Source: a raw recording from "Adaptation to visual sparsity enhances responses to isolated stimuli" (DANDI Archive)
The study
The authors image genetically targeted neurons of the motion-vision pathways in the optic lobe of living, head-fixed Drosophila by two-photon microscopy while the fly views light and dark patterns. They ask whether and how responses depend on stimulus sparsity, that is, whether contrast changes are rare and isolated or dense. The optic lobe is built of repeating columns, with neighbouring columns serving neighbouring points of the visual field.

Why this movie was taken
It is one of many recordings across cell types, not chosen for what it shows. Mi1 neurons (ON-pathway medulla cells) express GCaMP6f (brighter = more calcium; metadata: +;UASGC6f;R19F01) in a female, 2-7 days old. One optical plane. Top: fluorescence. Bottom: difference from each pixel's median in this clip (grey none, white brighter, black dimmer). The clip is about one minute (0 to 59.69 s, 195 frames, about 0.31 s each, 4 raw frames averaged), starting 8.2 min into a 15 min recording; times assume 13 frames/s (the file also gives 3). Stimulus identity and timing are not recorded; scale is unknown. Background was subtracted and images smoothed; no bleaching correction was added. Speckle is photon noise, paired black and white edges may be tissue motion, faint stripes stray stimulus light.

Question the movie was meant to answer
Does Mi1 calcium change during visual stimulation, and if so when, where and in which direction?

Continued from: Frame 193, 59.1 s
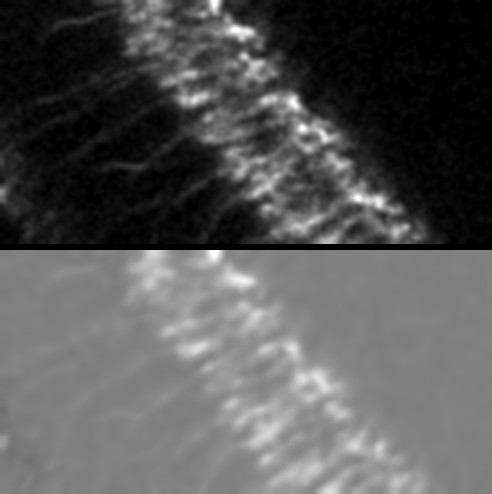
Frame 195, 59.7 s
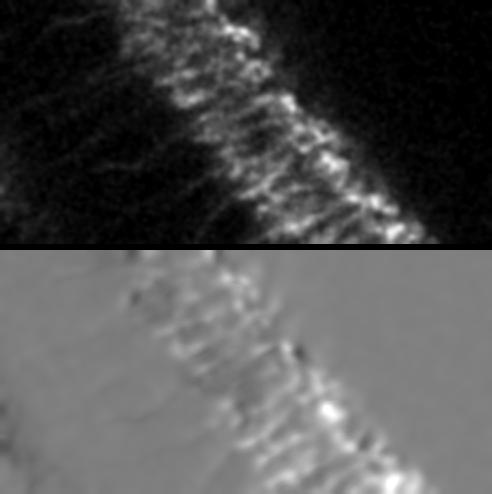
Mi1 columns leave the last surge unevenly: the near half loses calcium while some far-half columns are still gaining it. By 59.4 s near-end arbors have eased and the neurite-facing side at mid-band is close to median, yet two far-half patches in the probable T4-contacting layer brighten further. By 59.7 s the near end's neurite-facing margin and part of mid-band are at or slightly below median, while those patches stay strongly raised.

The near half rose first and now fades first, so its drive probably began and ended earlier, as local contrast reaching columns in turn could produce through L1's inhibition. Early fading at that margin has recurred after several surges, however, so faster calcium clearance or weaker drive there remains possible.

Neurites and edge spots dim, and a dark-bright pair marks the T4-contacting margin, so displacement or focus loss probably exaggerates the decline. It would not readily explain the far-half gains, which support a real calcium difference between columns.

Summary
Mi1 neurons relay brightness increases through the medulla's columns. From other work, light lifts L1's glutamatergic inhibition, with GABA receptors also contributing (PMC6845231); Mi1 depolarises, calcium enters, and Mi1 excites T4. Here Mi1 calcium, reported by GCaMP6f, rose and fell irregularly throughout the minute. Shared surges, about 20 to 45% above median (2.5, 22.8, 36.9, 43.1, 55.1 s), alternated with broad troughs, about 35 to 60% below (14.5, 19.7, 25.2, 40.6, 44.0, 46.8, 53.8 s), and some rises lasted for seconds (9.8–12.3 s). Columns also diverged. A one-column unit before mid-band rose about 60% above median at 24.3 s between dimmer neighbours, and was first to recover after several troughs. The two halves of the band also differed, the near half recovering while the far half stayed low at 35.7 and 58.5 s. Broad drive combined with local contrast probably explains this pattern. The tissue lay about a quarter of a column out of place for much of the first 15 s and shifted again later, most at 55.7 s; blur exaggerated the 29.5 s trough.

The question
The movie answers this partly. Mi1 calcium very probably changes in both directions, repeatedly, across most of the band and both arbor margins. The swings remain when tissue displacement is followed, and averaged troughs show nearly the same arbor pattern as surges at less than half the brightness, so focus loss is not their main cause. The best evidence that columns differ is the unit before mid-band: its signal spans both margins, continues into one neurite and is largely independent of tissue movement. The split between halves is weaker evidence, because it varies with sideways displacement (correlation about 0.8). Neurites are not a still reference, since they share the arbors' fluctuations and carry column-specific signals. Whether visual stimulation caused these changes is not shown, because stimulus identity and timing are missing; spontaneous or state-related activity could contribute. "Below median" means lower than usual in this clip, not necessarily below rest. The movie cannot compare sparse with dense stimuli. Band thickness and neurite spacing suggest M9/M10 arbors with shafts arriving from M5, but layer identity is inferred.

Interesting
1. The unit before mid-band kept its own timing: raised at 24.3 s, ahead in recovery at 40.9, 44.3, 47.1 and 49.8 s, yet lagging at 45.8 s. It may see different local contrast. Confidence is moderate; mapping receptive fields column by column and repeating identical stimuli would test this.

2. The imbalance between near and far halves tracked sideways tissue movement and tended to change slightly before it. A moving pattern might drive both columns and the fly's own movement, or the plane might tilt as the brain moves. The near end's neurite-facing margin, which often faded first (31.4, 50.8, 59.7 s), did so with the same movement, so faster calcium clearance in that layer is not needed. Confidence is low; a calcium-insensitive reference, volumetric imaging and behaviour tracking would test it.

3. The steepest shared falls were alike, losing about 34 to 39% in one 0.3 s frame (38.5, 43.7, 53.5, 57.5 s and others). GCaMP6f's off-rate of 1 to 5 per second (PMC5138832) may set this ceiling, so Mi1 calcium itself could fall faster, if the assumed frame rate is right. Confidence is moderate; faster sampling or a voltage indicator would test it.

